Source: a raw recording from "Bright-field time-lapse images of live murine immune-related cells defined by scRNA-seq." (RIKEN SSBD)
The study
The depositors filmed single live mouse cells, then isolated each with an automated cell picker and used single-cell RNA sequencing to give its type. One set covers three cell lines (T cell, leukemia, hematopoietic progenitor), imaged as a mixture (inferred from the file name); the other covers primary blood CD4+ T, CD8+ T and B cells.

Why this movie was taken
It is one of many recordings pairing a cell's appearance over time with its sequencing-defined type; it was not chosen for a particular event. This cell was assigned to the hematopoietic progenitor line. No treatment, stimulus or control is recorded; medium, temperature and substrate are unknown. Greyscale bright field, 20x objective, one focal plane, no fluorescent marker: brightness is optical contrast and depends on focus. 30 frames, 1 min apart, 0 to 29 min. The field is a 32 x 32 µm crop, enlarged 4x from 100 x 100 px (0.08 µm per pixel as shown, true sampling 0.32 µm), with fixed contrast and no averaging. The crop appears re-centred on the cell in each frame (inferred), so travel cannot be read, and any neighbours or debris may shift. Any other cell in view is of unknown type.

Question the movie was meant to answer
What do the outline, size and internal texture of this cell look like over 29 min, and do they change?

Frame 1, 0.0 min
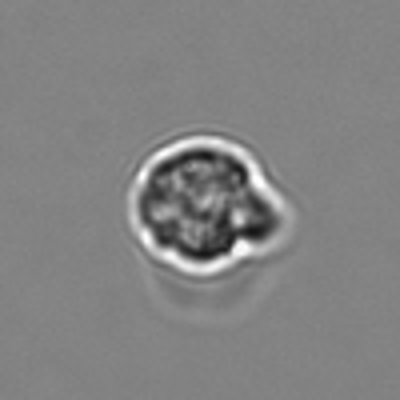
The system is a single mouse hematopoietic progenitor-line cell, a type that normally grows in suspension, with a large nucleus in a thin shell of cytoplasm. Beneath its membrane lies an actin-myosin cortex, whose tension rounds the cell up. In blood cells generally, local actin polymerisation pushes out protrusions, while a weak spot in the cortex lets internal pressure inflate a bleb. The recording tests how stable this cell's outline, size and texture are over 29 min, with no known stimulus.

The cell starts out intact but polarised in shape. Its main body is about 11 µm across including the rim, and one flank extends a blunt lobe a few micrometres long, set off by a notch, so cortical tension is not uniform. The lobe is dark and contains some structure, which suggests cytoplasm has entered it; whether it is an actin-driven pseudopod, a bleb or a uropod-like tail cannot be told from one frame. The mottled interior probably combines nucleus, organelles and granules, but no nuclear border is resolved. The continuous sharp rim argues against lysis.

A faint crescent reaching nearly 4 µm beyond the adjacent edge may be a very thin lamella spread on the substrate, or an out-of-focus fringe; if it is a lamella, it should change shape over the coming minutes.

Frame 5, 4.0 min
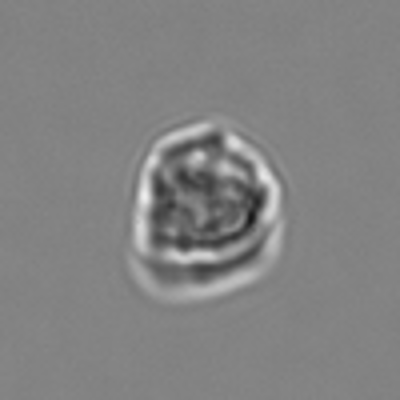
The cell is actively remodelling its cortex, replacing its protrusions within a minute or so while the main body stays about 11 to 12 µm across including the rim. The faint crescent is gone by 1 min, returns on another flank at 2 min as a stronger band about 3 µm deep, narrows to a thin rim at 3 min, and by 4 min is again about 3 µm deep. That turnover argues that it is a real part of the cell, not a fringe. Its smooth outline and lack of granules fit either an actin-filled lamella that excludes organelles or a broad bleb; the edge persisting between band and body fits both.

The blunt lobe has also gone from its original flank. A small knob appears elsewhere at 1 to 3 min, leaving only a notched corner at 4 min. From 2 min it lies roughly opposite the crescent, as a contractile rear would, but cell rotation between frames cannot be excluded. The interior texture rearranges too, probably as organelles move or the cell turns through focus.

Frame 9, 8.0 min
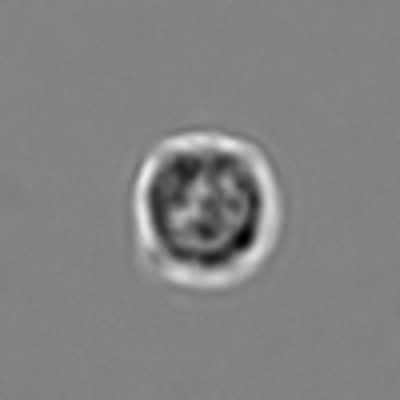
The cell withdraws its broad protrusion and rounds up, as expected if cortical tension becomes more even, but the relaxed shape is not held steadily. At 5 min the band is slightly narrower, about 2.5 µm between rims, its outer rim is sharper, and the edge dividing it from the body has broken down to a short arc. A second pale cap, nearly 2 µm deep and without resolved granules, now separates rim from dark interior at the opposite end, so protrusion is no longer confined to one side. By 6 min both have merged into a nearly round cell about 12 µm across, including its bright rim.

This sequence slightly favours a bleb: in other cells, a new contractile cortex forms under the bleb membrane and draws it back within one to two minutes (PMC4632591). A lamella thickening as cytoplasm flows in, or the cell tilting, would look similar.

At 7 min the cell briefly forms a pointed corner, with an inner arc about 2.5 µm inside the rim, and a pale bulge on another flank, so the 5 min arrangement partly recurs; softer focus may exaggerate it. It rounds again by 8 min, leaving a faint small bump. The interior stays textured and the rim closed, so the cell shows no sign of lysis or sustained swelling.

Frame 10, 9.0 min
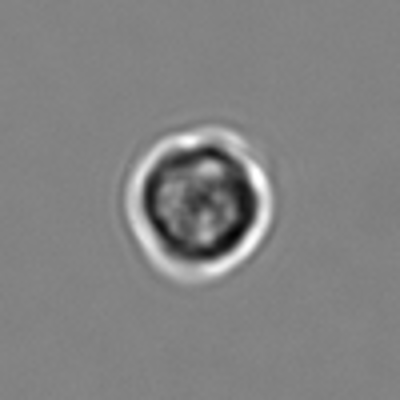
The cell stays rounded but its cortex is still active: within this minute it loses the faint bump seen at 8 min and raises a shallow bulge on a different, roughly opposite flank. The new bulge is about 5 µm wide and at most 1 µm high, with a smooth outline and no resolved granules. It could be a small bleb, where the membrane has lifted from a weakened cortex, or a short actin-driven ruffle. Because the cell may have turned between frames, one bump moving around with the body cannot be excluded.

The cell's overall size is unchanged at about 12 µm including the rim, so these deformations probably redistribute its surface and cytoplasm without swelling it. The interior now shows a more continuous dark periphery around a mottled centre. This may reflect more even rounding, but a small focus change would do the same, so the ring cannot be taken as cytoplasm around a nucleus.

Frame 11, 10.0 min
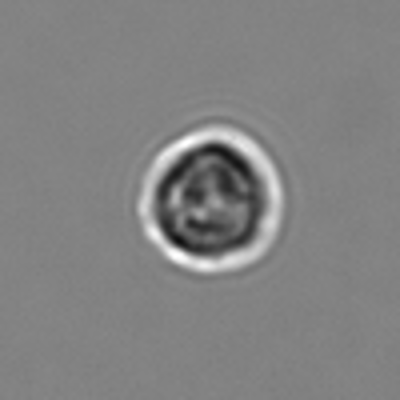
The cell takes back its shallow bulge within a minute and becomes more compact, consistent with the cortex regaining even tension there. The two notches that bounded the bulge have smoothed out, leaving only a blunt peak on that side, and the long axis shortens from about 12.5 to 12 µm including the rim. A lifetime of a minute or two fits a small bleb re-covered by contractile cortex, but a collapsing ruffle would be just as quick. Relaxation is incomplete: a slight corner, well under 1 µm high, now marks another flank. It is too small to call a new protrusion.

The interior changes more than the outline. The bright patch beneath the former bulge is gone, and several dark patches, including a curved one about 4 µm long, now stand out. Such wholesale rearrangement probably means the rounded, perhaps loosely attached cell rolled or shifted in focus, though organelle movement or a refolding nucleus may contribute. The rim remains continuous, with no sign of lysis.

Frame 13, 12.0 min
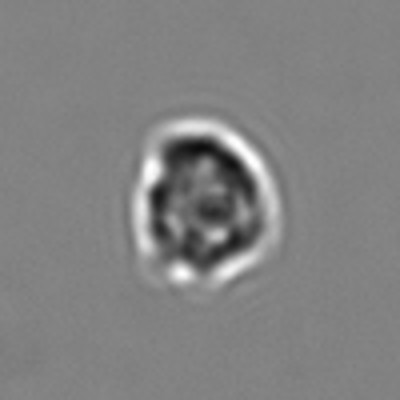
The cell breaks its compact state with a new round of protrusion, so the even cortical tension inferred at 10 min was brief. At 11 min it puts out a thin crescent, about 9 µm along its base and nearly 2 µm deep, beyond a body whose rim stays complete beneath it. This resembles the bands at 2 to 4 min and suggests a recurrent behaviour. A lamella or a bleb over persistent cortex both fit.

By 12 min the crescent is gone and the body is angular, its long axis stretched from about 12 to 13.5 µm without narrowing, so its projected area rises by roughly 10 to 20%. One flank is indented beside a bright spot; the rim is broken near one pole, with another bright spot and faint outlines outside. The notches are probably necks between small, thin bulges, with uneven contraction drawing in the cortex between them. Some blurring suggests a focus shift, and the cell may have rolled.

The rim is no longer continuous, which weakens that earlier argument against lysis, but the dark, structured interior still argues against rupture. With no view of thickness, the larger outline more likely reflects flattening or blur than swelling.

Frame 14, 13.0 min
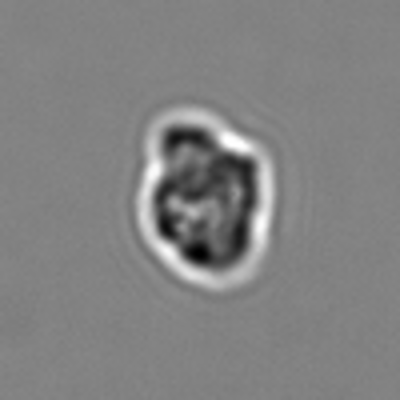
The cell polarises its shape again, pushing cytoplasm into a blunt lobe at one end while its body narrows. The long axis lengthens from about 13.5 to 15 µm and the width falls from about 12 to 11 µm, so the projected area barely changes: this is redistribution rather than swelling. The lobe, about 6 µm wide including its rim, is set off by two notches. One lies where the flank was already indented at 12 min; the other is new, where the edge had been smooth.

Paired notches suggest a contractile neck, with cortical tension squeezing contents past it, but actin-driven extension through a stiffer cortex would look similar. The lobe is dark and structured like the one at 0 min, unlike the thin crescents, so it is probably thick and cytoplasm-filled.

The broken pole has regained a continuous rim, so that gap probably reflected small bulges or focus, not rupture. The interior has rearranged again, so some rolling remains possible.

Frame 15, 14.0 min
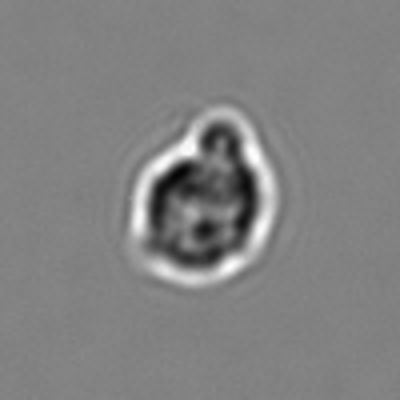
The cell keeps its polarised shape for a second minute but sharpens it: the body rounds up while the lobe narrows into a knob, from about 6 to under 5 µm wide including the rim. The long axis stays near 15 µm, so the lobe is being remodelled rather than withdrawn. Tighter cortical contraction around its base, with some contents flowing back into the body, would explain this. The knob remains dark and structured, and its paler core runs into the body, so the two probably still share cytoplasm. This could be a uropod-like tail or a constricted bleb.

The deeper notch has switched sides of the lobe, so the cell may have rolled about its long axis; replacement by a new lobe is also possible.

Roughly opposite the knob, the rim fades over about 2 µm and the dark interior reaches toward the gap. A small thin bulge or local defocus could cause this; with the body still compact and textured, rupture is unlikely.

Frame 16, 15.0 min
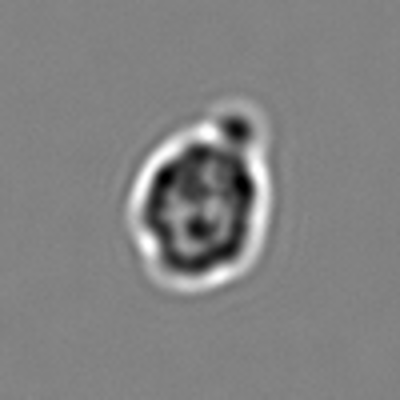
The cell tightens the junction between knob and body while keeping the knob outside, so its polarity lasts a third minute. The knob's dark core shrinks to a compact spot about 2 µm across, and the paler channel that joined it to the body gives way to a narrow grey band beneath it. This suggests that a contractile neck is squeezing contents back into the body, which is now oval, about 13.5 by 11 µm including the rim. Total length grows from about 15 to 16 µm. Because the knob's rim is faint, it may instead have tilted out of focus. Nothing shows it has pinched off.

A dark spot inside the body stays in nearly the same place, which makes a large roll unlikely over this minute and favours real remodelling of the knob. Persistence fits a uropod-like tail somewhat better than a quickly healing bleb.

Opposite the knob, the faded rim has closed into an indented flank, as if a small bulge was pulled back; this further weakens rupture.

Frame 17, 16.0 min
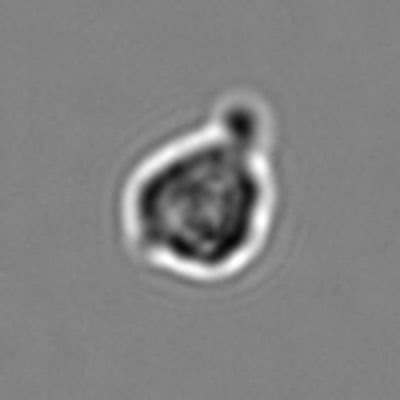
The cell keeps its knob for a fourth minute while the body behind it shortens and broadens from about 13.5 by 11 to 12.5 by 12 µm including the rim, so contents are probably being redistributed rather than the cell swelling. The knob stays under 5 µm wide, and a grey stalk about 2 µm across now joins its dark core to the body where a paler band lay at 15 min. Continuity through this neck argues against pinching off, and suggests that the apparent closure was incomplete or partly an effect of tilt. A long-lived, narrow-necked knob still fits a uropod-like tail better than a simple bleb.

Roughly opposite, the flank that was indented now pushes out as a blunt corner with a faint, broken rim, much as at 14 min. Repeated weak protrusion there would suit a front-rear axis, but without travel data this is a guess. The body's dark spot has given way to finer mottling, through organelle movement, rolling or focus.

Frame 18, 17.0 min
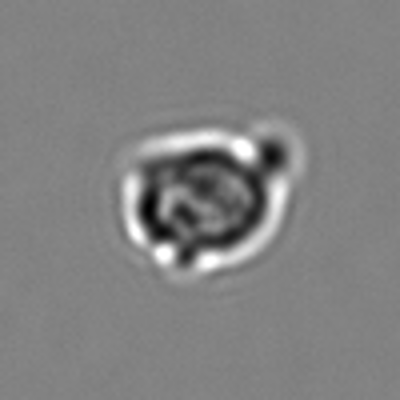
The cell keeps its knob for a fifth minute while its cortex opens at new places, so it is no longer organised along one simple axis. The knob's dark core is still about 2 µm across but sits nearly 1 µm closer to the body on a shorter stalk, and a continuous dark body edge runs beneath it. Partial retraction against a tight neck would explain this, as would tilting.

On a far flank, a narrow dark process about 1.5 µm wide now pierces the rim between two bright shoulders, with a faint outline beyond. It resembles a miniature of the knob, so it is probably a small bleb or pseudopod pushed through a local cortical gap. A separate corner has a fading rim.

The knob has swung about 30° around the body, but the other gaps do not shift by the same angle, so in-plane turning alone cannot explain the change. This weakens the front-rear axis guessed at 16 min. The body is now about 13.5 by 11.5 µm including the rim, without clear swelling.

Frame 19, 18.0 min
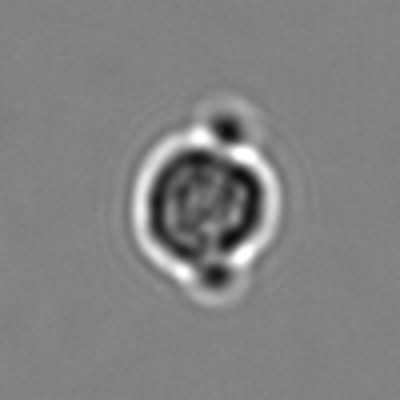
The cell inflates its small process into a second knob, so it now carries two on nearly opposite flanks. The process, about 1.5 µm wide at 17 min, now has a dark core about 2 µm across inside a faint rounded outline 5 µm wide. A pale channel runs to it through a gap in the body's dark edge, suggesting that pressure is driving cytoplasm through a weak spot in the cortex. This speed and shape favour a bleb, though a pseudopod is possible.

The older knob persists for a sixth minute, again set off from the body by a greyer neck. A matching second knob weakens the uropod-like reading and suggests that both may be narrow-necked blebs.

The body rounds to about 12 µm and closes its faded corner, so filling the knob probably relieves tension elsewhere. Both knobs have shifted around it in the same sense, by unequal angles, so partial rotation probably contributes. Sustained blebbing can accompany apoptosis, but the body shows neither clear shrinkage nor fragmentation.

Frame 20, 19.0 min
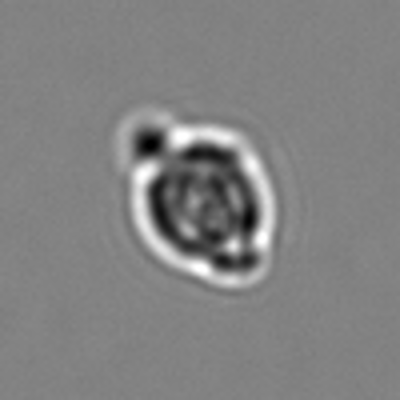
The cell now handles its two protrusions differently: the older knob persists for a seventh minute, while the younger one broadens and partly merges with the body. The younger knob's single dark core gives way to two spots in a lobe about 6 µm wide with a sharper, continuous rim, reaching slightly less far than before. A widening neck with new cortex under the bleb membrane would explain this, as would conversion into a pseudopod; a bright spot at its base may be a remaining fold.

The older knob keeps its compact core of about 2 µm, and a grey channel reaches it through a gap in the body's dark edge, so it is probably not sealed off. It has swung roughly 60° around the body but the lobe only about 20°, so simple in-plane rotation cannot explain both; rolling or a migrating neck may contribute. The body narrows to about 11 µm across the axis joining them, fitting redistribution rather than swelling, and shows no fragmentation.

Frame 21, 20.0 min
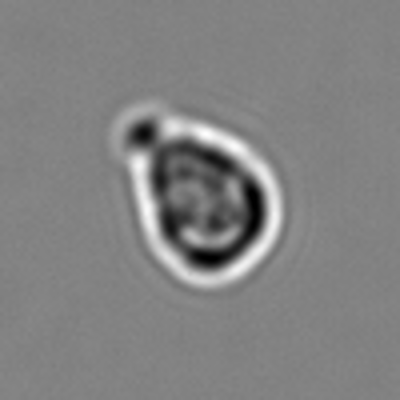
The cell absorbs its younger lobe into the body but keeps the older knob for an eighth minute, restoring a single axis. Both notches flanking the lobe are gone, and a smooth, continuous rim runs round a broad end, while the opposite end tapers to the knob. Overall length stays near 17 µm and width near 11 µm, so the cell has reshaped without clear swelling. A new cortex spreading under the lobe's membrane while its neck dissolves would explain this quick merger, as a healing bleb does in other cells.

Where the lobe met the body, two bright patches give way to one arc about 5 µm long behind a thick dark margin. This may be a remaining fold or the nucleus-cytoplasm border, though focus could also contribute.

The knob hardly swings this time and keeps its core of about 2 µm, joined to the tapered end by a narrow grey neck. The different fates of the two protrusions partly revive the uropod-like reading weakened at 18 min, but a long-lived constricted bleb remains possible.

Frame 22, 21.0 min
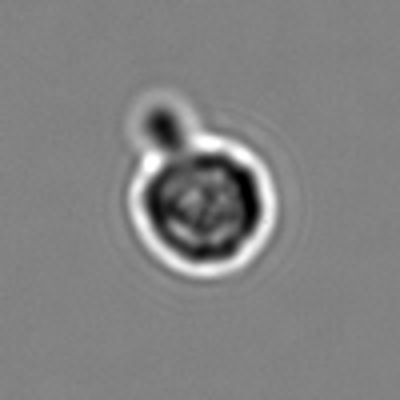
The cell rounds up its body and probably squeezes cytoplasm into the older knob, which persists for a ninth minute. The body shortens from a tapered shape about 14 µm long to a nearly circular 11.5 µm including the rim, while the knob's dark core lengthens from about 2 to nearly 4 µm inside a more complete, faint outline. Cortical contraction could drive this transfer, though the cell may also have thickened out of the plane or the knob tilted into view.

Two bright shoulders now flank the neck, and the body's dark edge fades to grey beneath the knob, so an open cytoplasmic channel is likely. Refilling by itself would suit a pressure-driven bleb, but blebs in other cells are drawn back within one to two minutes (PMC4632591). A knob this old therefore needs a stabilised, constricted bleb or a uropod-like tail.

The internal arc at the opposite end splits into two short segments but stays roughly in place, arguing against a large roll and favouring a real internal boundary or fold. The rounded body shows no fragmentation.

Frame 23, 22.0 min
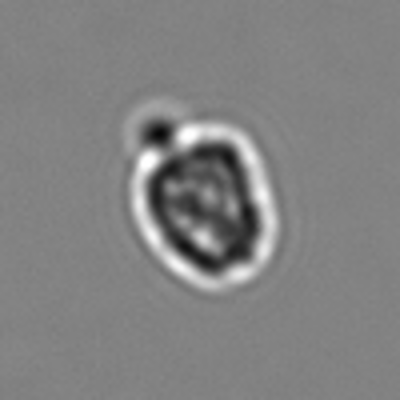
The cell probably returns cytoplasm from its knob to the body, partly reversing the filling inferred at 21 min, while the knob persists for a tenth minute. The knob's dark core shortens from nearly 4 to just over 2 µm, a narrow pale-grey band now separates it from the body, and the body's dark edge beneath it has partly re-formed. A tightening contractile neck would explain this, although tilting could hide a channel; nothing shows the knob has pinched off. Filling and emptying within two minutes fits a pressure-driven, constricted bleb, without excluding a uropod-like tail.

The body elongates from about 11.5 µm across to 13.5 by 11 µm including the rim, more than the knob's small volume could account for, so the cortex must also be relaxing unevenly or the cell flattening. Its far end becomes angular, with a shallow indentation in the dark margin. One bright segment of the internal arc remains as a brighter patch while the other is lost, which weakens the case for a stable internal boundary. The rim stays continuous around the body, without fragmentation.

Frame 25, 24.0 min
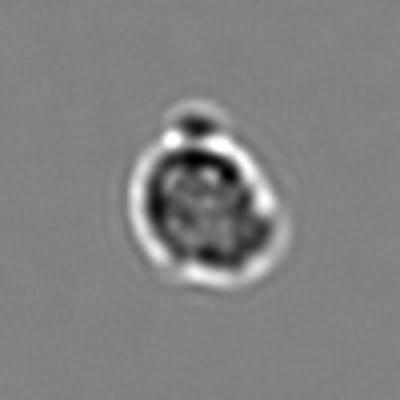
The cell keeps its old knob into a twelfth minute and, between 23 and 24 min, reopens its cortex elsewhere. At 23 min its rim is nearly continuous around the body and the knob sits closer to it, as if partly drawn in. By 24 min a blunt lobe about 5 µm wide bulges beside a bright notch, near a slight indentation already present at 23 min. Its rim is faint and its interior dark, so pressure has probably pushed cytoplasm through weakened cortex, although a pseudopod would look similar. A second, smaller rim gap may be another bulge or a focus effect.

The knob's core flattens to about 3 by 1.5 µm against the body, across a pale-grey band. This suggests a shorter neck, or tilting, since the knob also swings about 25°.

The internal pale arc returns at 23 min, so its loss at 22 min was weak evidence against a real boundary. It vanishes as the body broadens to about 13 by 12 µm, probably through flattening or rolling. The retained texture and compact body still argue against lysis.

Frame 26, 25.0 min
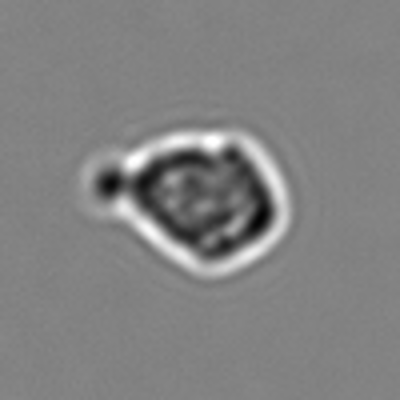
The cell reabsorbs most of its new lobe while extending the old knob again, which persists into a thirteenth minute. The lobe's faint rim is replaced by a continuous bright one along a low corner, consistent with contractile cortex re-forming beneath a bleb membrane; a collapsing pseudopod could look similar. A bright notch beside a small dark spot probably marks what remains of its neck.

Knob and notch both swing about 75° in the same sense, so the whole cell probably turned roughly in plane. The knob's core rounds to about 2 µm and a grey stalk joins it to a tapered body end, restoring overall length from about 15 to 17 µm. Partial re-extrusion, or tilting back into view, would explain this.

A broken pale arc about 4 µm long returns on the side away from the knob, as at 23 min. Its recurrence there supports a real fold or internal boundary hidden at times by focus or orientation, but it lies about 40° off its earlier bearing from the knob, so it is not clearly a fixed structure. The second rim gap has closed, and the similar-sized, textured body shows no sign of lysis.

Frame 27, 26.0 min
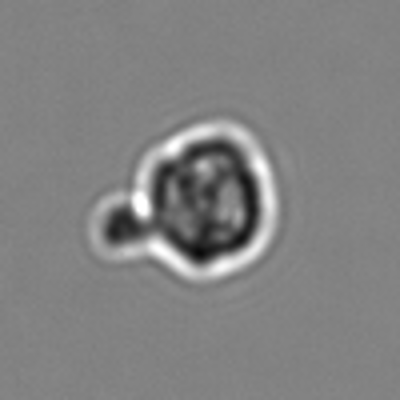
The cell probably pushes cytoplasm back into its old knob, which persists into a fourteenth minute, much as it did at 21 min. The knob's dark core enlarges from about 2 µm across to roughly 3.5 by 2.5 µm, a broader grey neck opens it to the body, and its faint halo sharpens into a rim nearly continuous with the body's. Cortex may be re-forming beneath its membrane, as suggested for the younger lobe at 19 min before it merged, but tilting into focus could also sharpen it.

The body's tapered end rounds off and its long axis now lies across the knob's direction, at about 13 by 11.5 µm including the rim, so the cortex is contracting unevenly without clear swelling. A new dark, pointed corner forms near the knob.

Knob and notch both swing about 30° in the same sense, so the cell probably turned in plane again. The pale arc survives only as a small patch roughly where that turn would carry it, leaving a fixed internal boundary uncertain.

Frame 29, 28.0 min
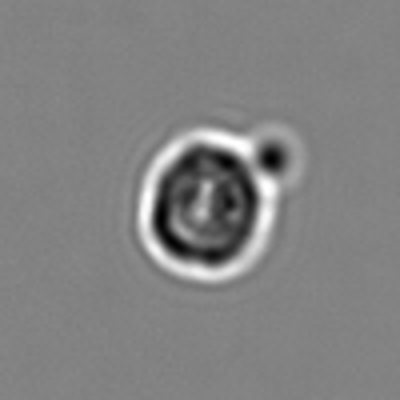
The cell appears to lose its old knob and then present one again within two minutes, so continuous persistence can no longer be claimed. At 27 min no separate knob is visible; a low corner with a faint rim and grey interior remains beside a bright notch. They could be the drawn-in knob and its neck, but only if the cell turned by about 100° in a minute, and neither the interior texture nor the pale arc moves with such a turn. The knob may instead have tilted above or below the body while the corner formed separately.

By 28 min a knob stands about 85° further round from the corner, its compact dark core about 2 µm across. A pale-grey gap separates it from the re-formed body edge, so a tight neck or tilt is likely, but a new bleb or detachment cannot be excluded.

The pale arc shifts by a similar angle and lies opposite this knob, weak support for corner and knob being one structure on a turning cell. At 27 min the arc borders a rounded mottled region about 6.5 µm across, possibly the nucleus. The body narrows only slightly, to about 12.5 by 11 µm including the rim, without clear swelling or fragmentation.

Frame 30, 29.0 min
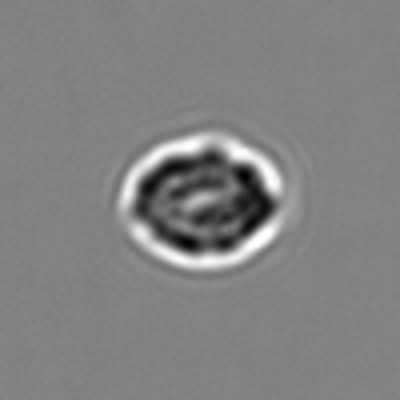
The cell ends the recording without a separate knob, most likely because it drew it back in, as it may have done at 27 min. A dark pointed corner now reaches a gap in the rim nearly 2 µm wide, with a faint outline beyond, about 35° round from the knob's last position. A central pale bar turns about 50° the same way, so modest rotation plus retraction fits, although the knob could be tilted behind the body or have detached and drifted away.

The body's long axis shifts further, by about 85°, so the cortex has probably reshaped the cell as well as the cell turning. It is now about 13 by 11 µm including the rim, with a second small rim gap roughly opposite and a low bump between, perhaps new weak spots.

Over 29 min the outline changed almost every minute, while size stayed similar and the mottled texture rearranged but persisted. Reversible blebs explain the bulges that came and went within a minute or two. The long-lived knob outlasts that cycle and fits a uropod-like tail at least as well: cultured human CD34+ progenitors switch between round and uropod-bearing shapes (PMC5531424), usually over longer times. Actin-driven protrusion and early stress remain possible.

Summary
This single hematopoietic progenitor-line cell behaves as a pressurised body held in by a contractile cortex. Known cortex mechanics suggest that tension rounds it up, while weak spots or local actin growth let protrusions out; neither was labelled here. The cell began with a blunt lobe and a faint crescent, and replaced thin crescents repeatedly until about 5 min, with a small knob roughly opposite at 2 to 3 min. It was mostly rounded from 6 to 10 min, then raised another crescent at 11 min and became angular at 12 min.

At 13 min it pushed out a dark lobe, which narrowed by 14 min into a knob that was present in every frame until 26 min. A second process appeared at 17 min, swelled into a knob by 18 min and merged with the body by 20 min. A further lobe rose at 24 min and was mostly reabsorbed by 25 min. No knob stood apart at 27 min, one was present at 28 min, and none at 29 min. Reversible blebbing fits the short-lived bulges; the lasting knob fits a uropod-like tail at least as well as a stabilised bleb.

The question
The movie answers this partly. The outline clearly changes, almost every minute: compare the blunt lobe at 0 min, angular body at 12 min, two protrusions at 17 min, single knob at 22 min and knob-free oval at 29 min. Body size shows no one-way trend: it is mostly 11 to 13.5 µm across including the rim. The whole projected area is about 110 to 120 µm² when the cell is compact, reaches about 140 µm² with protrusions out, and is near 120 µm² at the end; total length reaches about 17 µm. Volume is unknown, because one plane gives no thickness. The texture stays mottled, with a dark periphery present at 0 to 1 min and strong again from 9 min, but its details rearrange. Rolling, focus and organelle movement cannot be separated, so internal change is the least certain part.

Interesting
1. The cell alternates between compact and polarised shapes. Pale crescents occur only at 0 to 5 and 11 min, at first alongside a dark lobe or knob, and the narrow-necked knob dominates from 14 to 26 min. Three other cells of this line raised brief bumps, two of them with pale crescents, but stayed nearly round and kept no such knob. Cultured human CD34+ progenitors switch between round shapes and polarised ones with a lamellipodium and an opposite uropod, usually over longer times (PMC5531424). Confidence in the alternation is good, but in its cause low. Live F-actin and membrane markers would separate lamellae from blebs, and blocking Arp2/3 or myosin II would test the cause.

2. The old knob lasts about 13 min, whereas blebs in other cells are drawn back within one to two minutes (PMC4632591), and its younger neighbour merges within about three minutes. Its core enlarges at 21 and 26 min and shrinks at 22 min. A uropod-like tail, or a bleb held by a stable contractile neck that meters cytoplasm, could explain this. Persistence is fairly secure to 26 min, but filling is less so because tilt could mimic it. Fast 3D imaging with myosin, uropod and cytoplasmic markers would test this.

3. Knob and notch turn together at 25 and 26 min, and the interior texture turns roughly with the knob then and at 17 min, suggesting a loosely attached cell. A large turn at 27 min is not supported by the texture. Confidence is moderate for the smaller turns, but whether the cell or the fluid drives them is unknown. Uncropped movies, tracer beads and adhesive coatings would tell.

